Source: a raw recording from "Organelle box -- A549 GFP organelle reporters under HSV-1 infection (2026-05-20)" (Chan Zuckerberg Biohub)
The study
Live A549 human lung adenocarcinoma cells, each well carrying one of eight GFP-tagged organelle markers, were imaged with or without mCherry-tagged herpes simplex virus 1 (HSV-1) at MOI 3. The collection allows organelles to be compared between infected and uninfected cells.

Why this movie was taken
It is one of 16 fields from the infected RAB11A well; nine fields from well D5 are the uninfected control. It was not chosen for what it shows and may be uneventful. Four panels show one field: top left, GFP-RAB11A (recycling endosomes), a maximum projection that may not span the cells' whole depth; top right, label-free phase reconstructed from brightfield, one plane; bottom left, viral mCherry, which fills infected cells, one plane; bottom right, Hoechst (DNA), one plane. Spinning-disk confocal, 0.349 µm per pixel. Eight frames at 0, 3, 6, 9, 12, 15, 18 and 21 h after virus addition; cells can move, divide or detach unseen between frames. Fluorescence is shown at fixed contrast, gamma 0.7; the brightest parts can saturate. Bleaching, drift and focus are uncorrected. Fields of one well may overlap and are not independent replicates.

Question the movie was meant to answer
Over 21 h after virus addition, do the RAB11A signal, cell shape, viral mCherry and DNA stain change, and if so when and in which cells?

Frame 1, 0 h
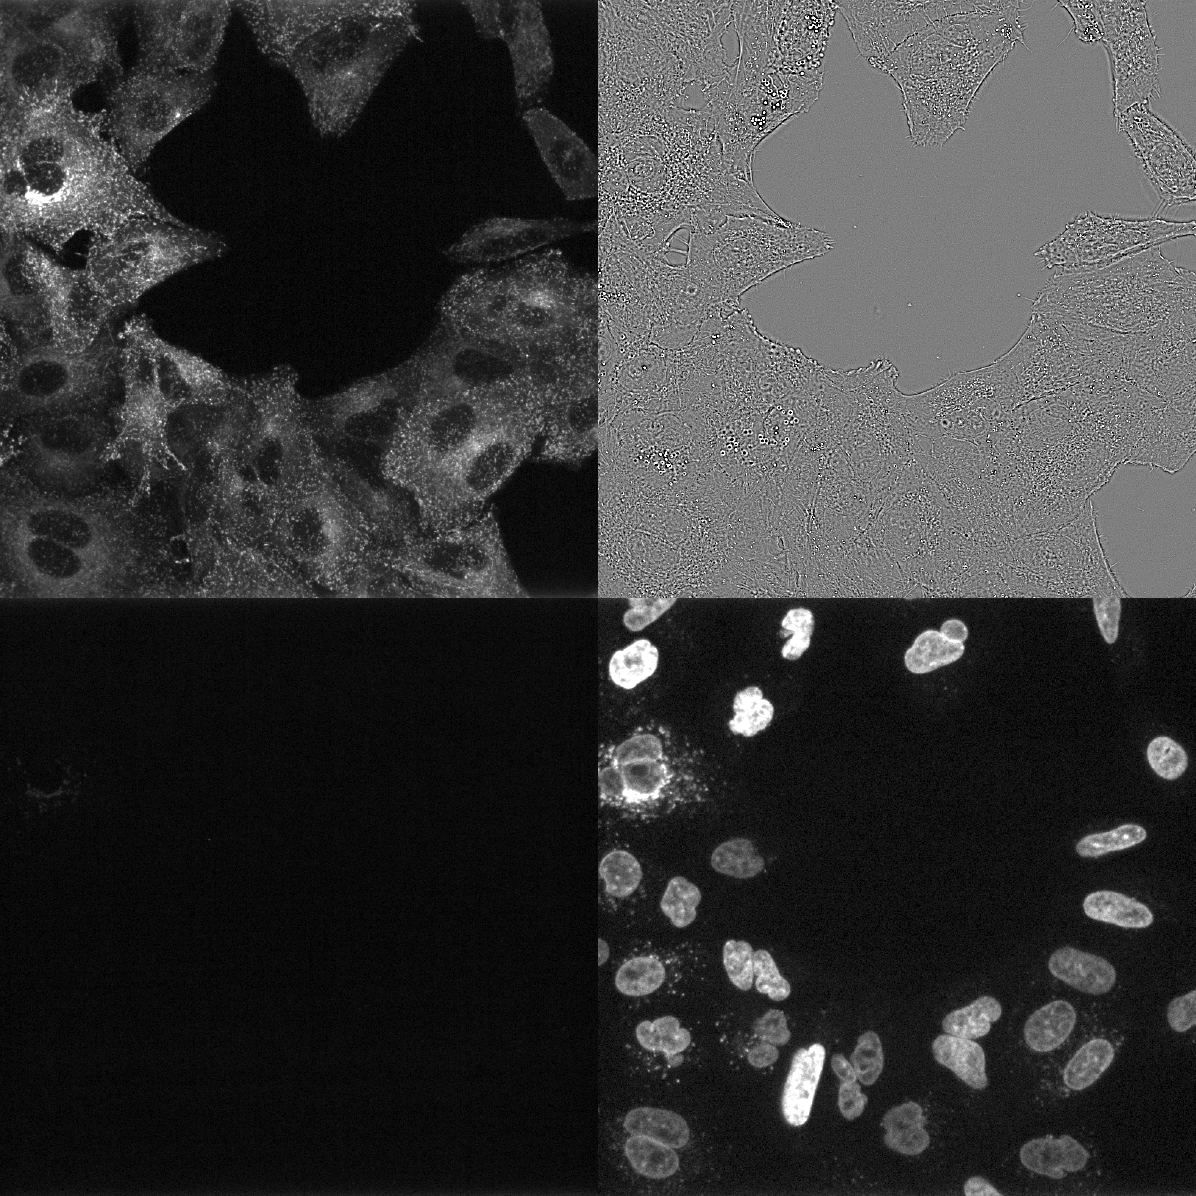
These A549 lung epithelial cells are spread in a partly confluent sheet around an open gap, and no infection is visible in them yet. RAB11A is a small GTPase that, in its GTP-bound form, recruits motors and tethers to recycling endosomes, returning internalised receptors and adhesion proteins to the plasma membrane. Here GFP-RAB11A marks many small puncta scattered out to the cell edges, with denser clusters beside some nuclei, probably the pericentriolar recycling compartment. A diffuse haze, likely the cytosolic pool, fills the cytoplasm and largely spares the nuclei.

HSV-1 delivers its DNA to the nucleus, replicates there and, in other work, wraps its capsids in endocytic membranes whose supply depends on RAB5 and RAB11. The experiment therefore asks whether infection reorganises this compartment. Viral mCherry should rise only once viral genes are expressed, and it is essentially absent now. The exception is one cell at the sheet's left, whose faint perinuclear granules also shine in the GFP and Hoechst channels, suggesting autofluorescent or dye-laden lysosomes rather than infection.

Hoechst shows mostly intact, textured nuclei. Several are lobed or paired, so irregular nuclear shape predates any visible viral effect. Phase shows flat cells with thin margins bordering the gap.

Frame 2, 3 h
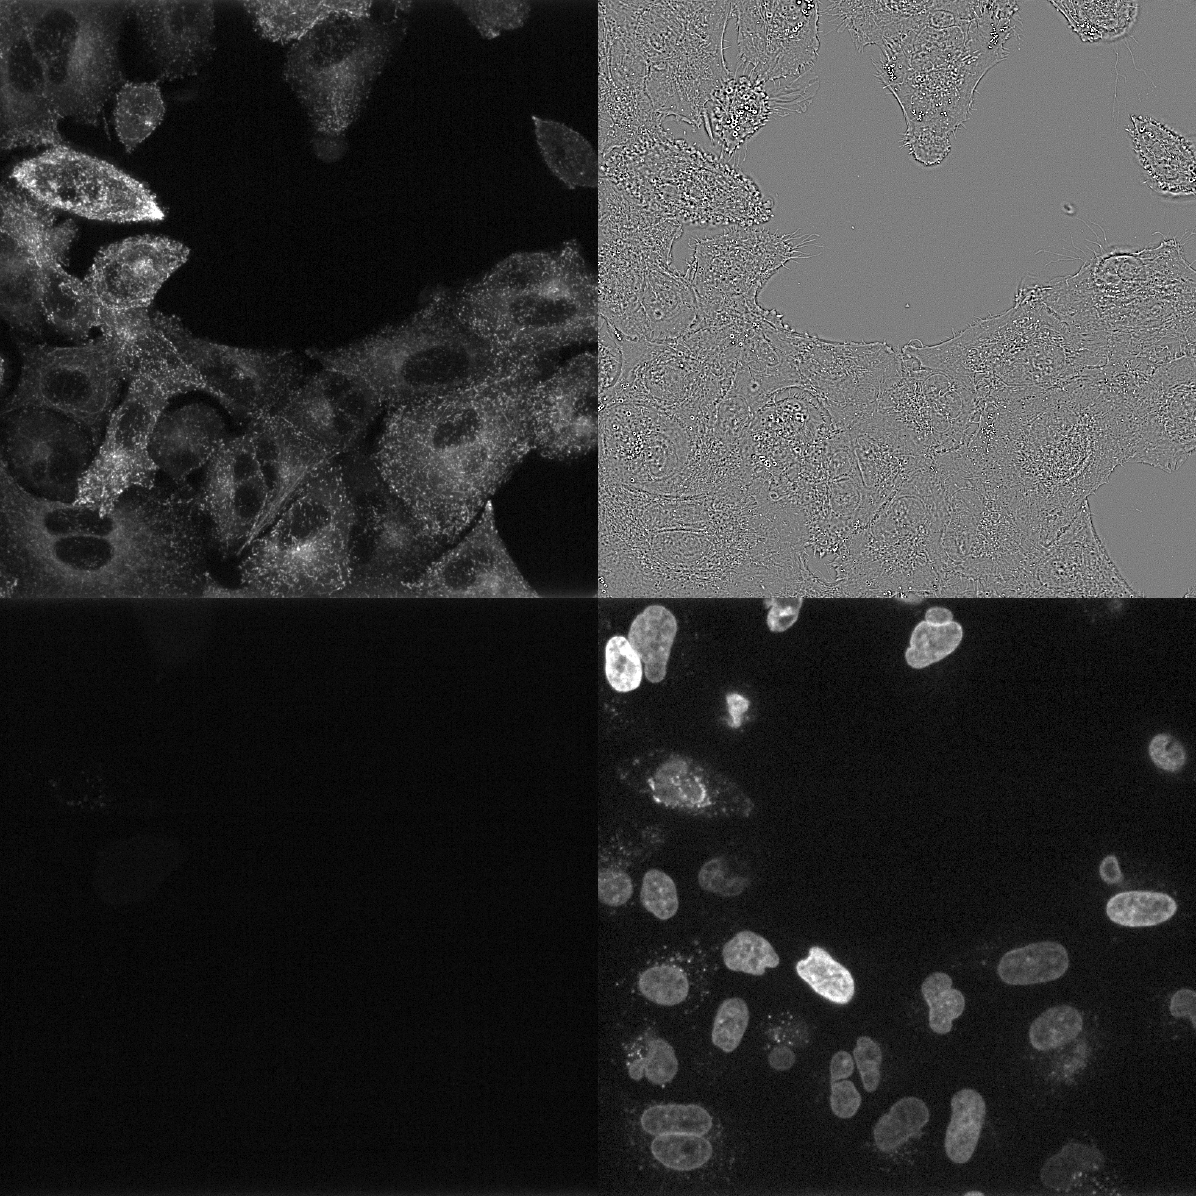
Viral gene expression is just becoming detectable, in two cells. A faint, diffuse mCherry haze fills the pointed cell at the sheet's left edge and, slightly brighter, one at the top. Both are dim but stand clearly above the empty gap, and uninfected fields show no such haze at 3 h. The pointed cell has also pulled back its tip, leaving retraction fibres in phase, and its dim nucleus has a darker, hollowed region. That could be early viral remodelling, but a fold or a change of focus would look similar.

Contraction is not limited to mCherry-positive cells. The granule-rich neighbour has drawn into a compact spindle, and its brighter GFP-RAB11A probably reflects thickening as membranes are packed into a smaller footprint. Its granular mCherry still fits autofluorescence. Above it, another cell has shrunk around a small, dense nucleus, possibly stressed or dying, with no clear mCherry. Across the gap, the long thin cell is gone from its place, and a rounded cell beside it trails long retraction fibres, also without mCherry.

Elsewhere RAB11A remains punctate, with perinuclear clusters in some cells, so no shared reorganisation is evident. The lower sheet has advanced into the gap, showing that its cells are still motile.

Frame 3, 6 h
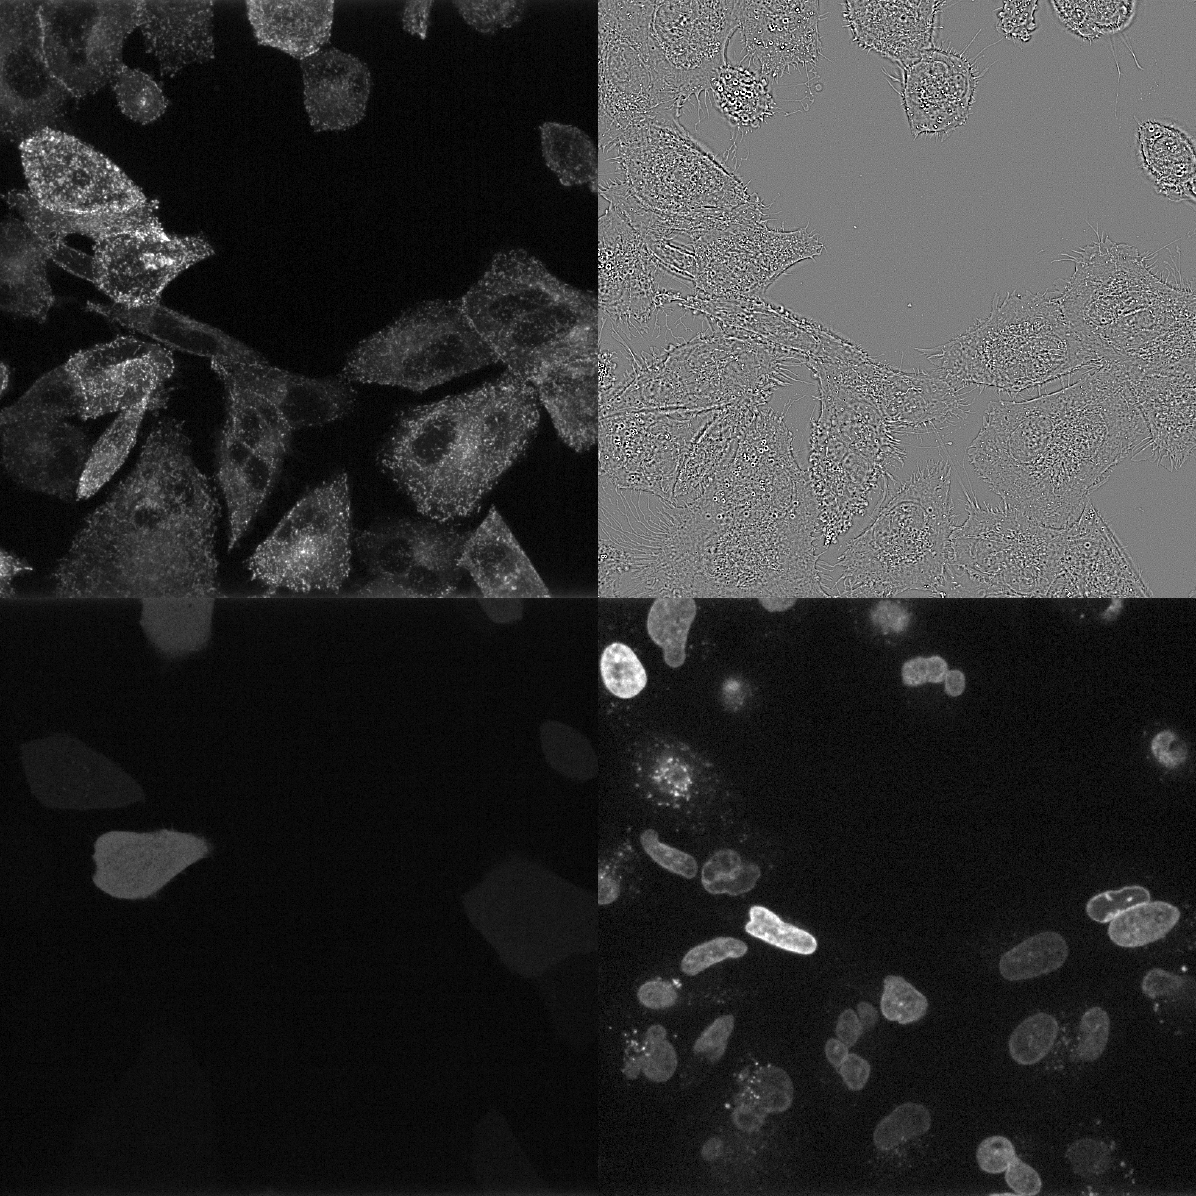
Viral gene expression is now unmistakable but unsynchronised. The pointed cell and one at the upper left fill with mCherry, which confirms the faint haze at 3 h, while others, including the granule-rich cell, are only beginning to glow. Different viral doses or times of entry could produce this spread.

The pointed cell's nucleus now has several dark chambers bordered by DNA strands. Faintly mCherry-positive cells beside the gap and at the right edge also have hollowed nuclei, the former with DNA drawn to a rim. Growing viral replication compartments pushing host chromatin aside, as known from other work, is the likeliest cause, so the earlier hollow now looks less like a fold or focus effect.

RAB11A has gathered into bright juxtanuclear clumps in the pointed cell, but remains scattered in most others. The lower sheet has reversed its advance: cells narrow and separate, trailing retraction fibres. Several, including the compacted upper cell, lack detectable mCherry, so contraction can precede reporter expression. Uninfected sheets keep spreading over the same 6 h, which makes general handling stress a weaker explanation. In fibroblasts, HSV-1 lowers integrin-adhesion and matrix gene products within 8 h [PMC7925104]; a similar loss of grip is possible here.

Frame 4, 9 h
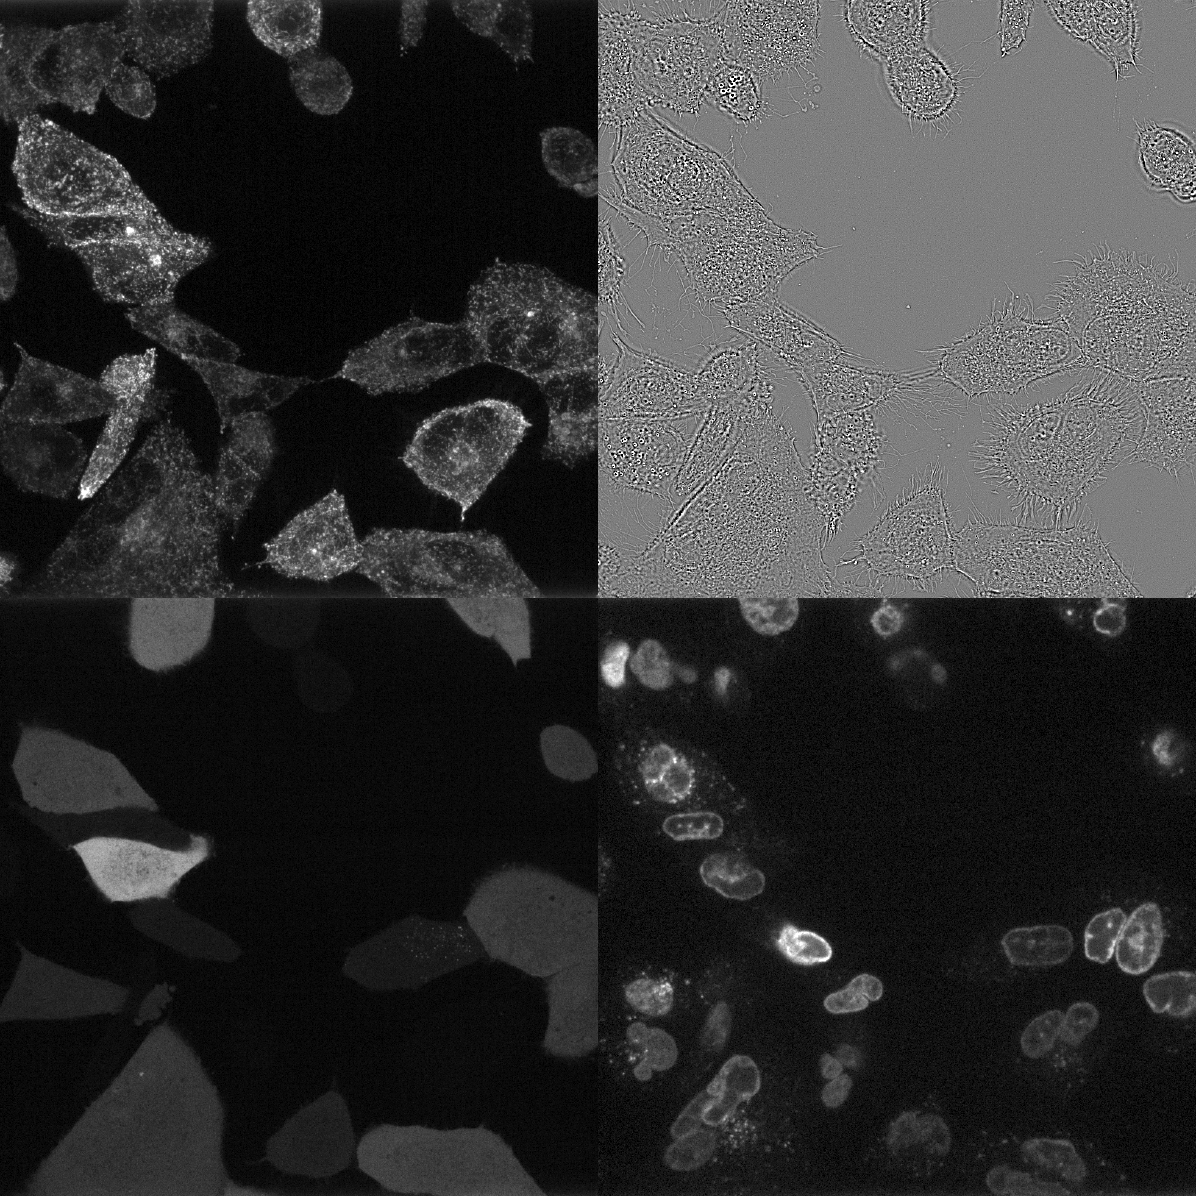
Viral gene expression has come up in much of the field, with each cell at its own stage. The new expressors are probably slow starters from the original inoculum, since a second round of spread this early is unlikely. mCherry has risen sharply in the pointed and granule-rich cells and newly appears in several others, including the small triangular cell in the lower sheet. That cell had already narrowed by 6 h, so some contraction does precede detectable reporter.

Nuclear remodelling is similarly widespread. The granule-rich cell now has large dark chambers, while the brightest nucleus and the right-edge pair have DNA drawn to a rim, probably by expanding replication compartments. Several do this while mCherry is still faint, so reporter brightness is a poor clock for nuclear stage.

RAB11A has condensed into compact juxtanuclear spots in the pointed cell, the thin cell beside it and a right-edge cell. Endosomes may be gathering at the microtubule-organising centre, though scattered puncta persist. One lower-right cell shrank, with brighter RAB11A at its margin, despite no clear mCherry or nuclear hollowing; early infection or general stress could explain it.

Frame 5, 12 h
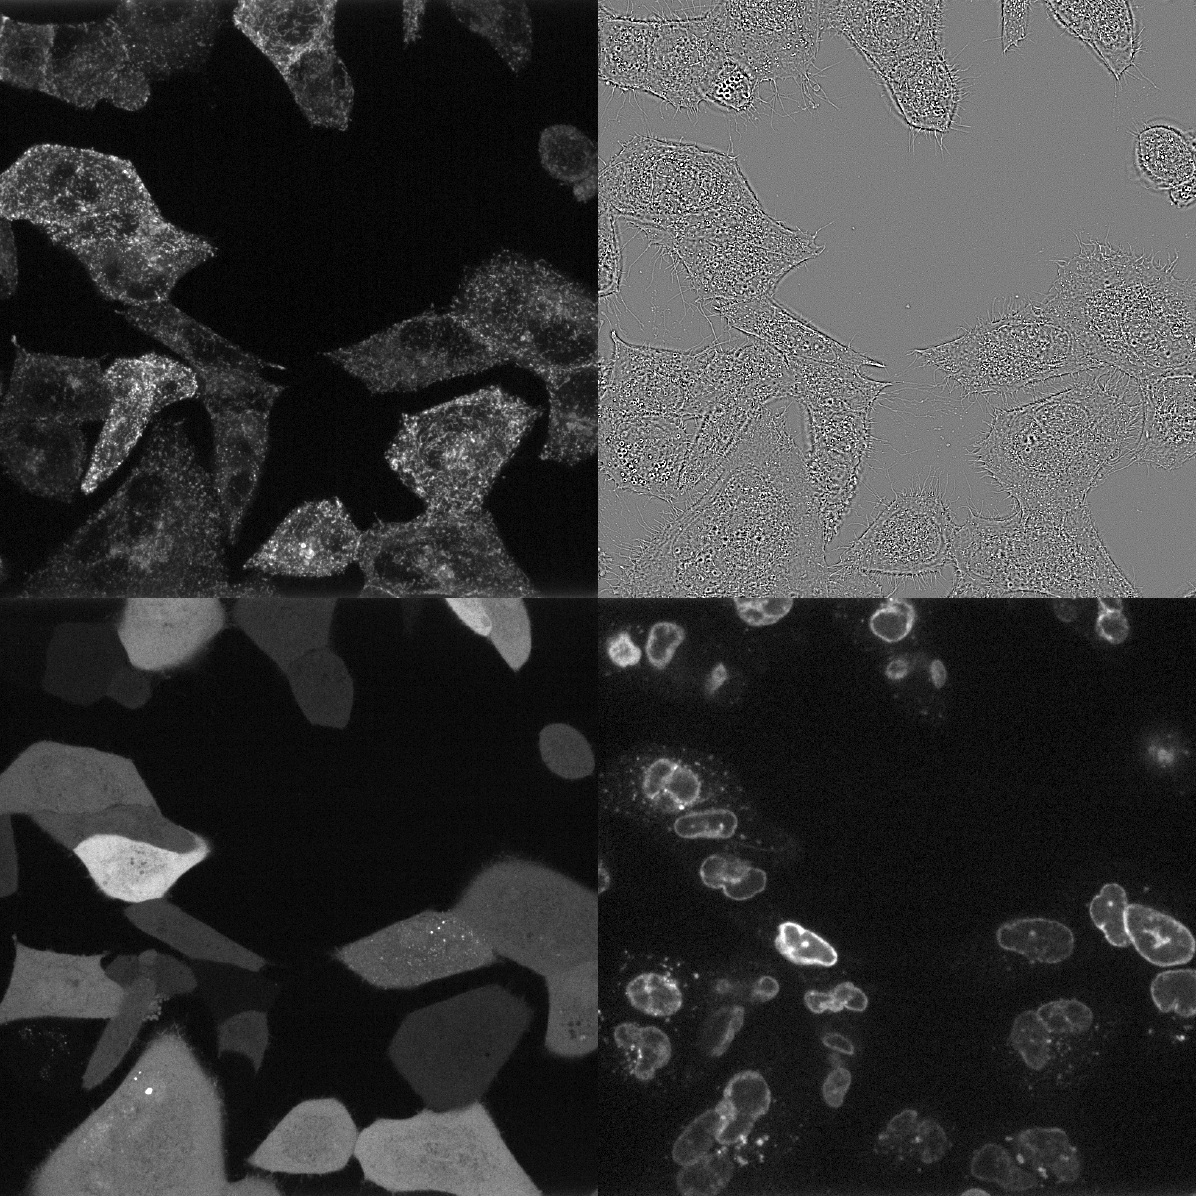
Nearly every cell in the field now expresses viral genes, though at very different levels. The lower-right cell that had shrunk without clear mCherry at 9 h now carries the reporter, and its paired nuclei have hollowed, so early infection becomes the likelier reason for that contraction. The triangular cell's mCherry also rises strongly. One lower-left cell still shows only granular signal, yet its lobed nucleus has dark chambers, again suggesting that remodelling can outpace the reporter.

RAB11A's compact juxtanuclear spots have dispersed in the pointed, thin and right-edge cells, so the gathering noted at 9 h was transient rather than a lasting endpoint. Coarser scattered puncta remain, while the triangular cell now has bright clusters. Endosome position may shift with infection stage or with microtubule reorganisation.

Contraction is also reversible: the rounded pair at the top has respread even as its mCherry rises. Bright mCherry puncta in two strongly expressing cells might be reporter collecting in lysosomes, or autofluorescence.

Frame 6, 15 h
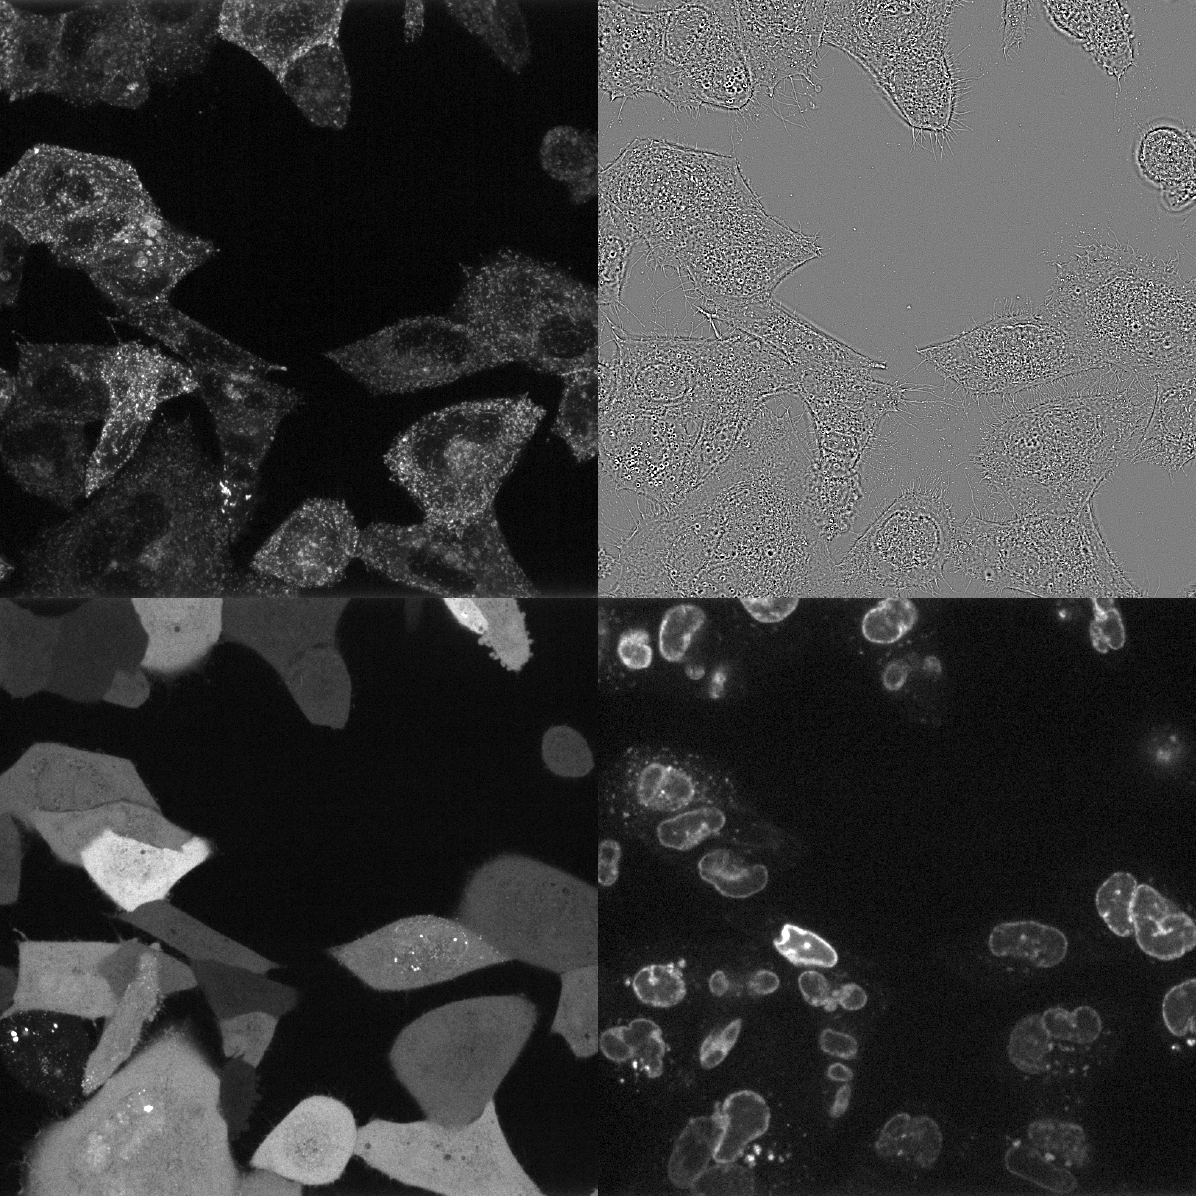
The late-starting cells are catching up, while morphological damage remains patchy. mCherry rises in the triangular cell, the lower-right cell and the cell beside the brightest expressor, and appears in the narrow cell at the tail of the lower sheet. That narrow cell is compact and holds new, very bright RAB11A clumps, possibly clustered or stalled endosomes.

RAB11A now gathers beside the nuclei of the lower-right cell, while the triangular cell's clusters have loosened into scattered puncta. This supports a transient, cell-specific gathering. The brightest mCherry cell and, more prominently, the cell bordering it above contain larger, rounder RAB11A bodies, perhaps swollen or fused endosomes.

Most nuclei keep thin DNA rims around dark interiors, consistent with established replication compartments. A strongly expressing cell at the upper edge now blebs, suggesting cortical failure or early death, but most cells stay attached.

The lower-left cell has switched on the viral reporter: a weak diffuse mCherry now fills it, after its nucleus had already hollowed. Its granules brighten at the same time and mostly do not coincide with Hoechst granules, and uninfected cells have none like them. Reporter collecting in lysosomes is therefore likelier than autofluorescence.

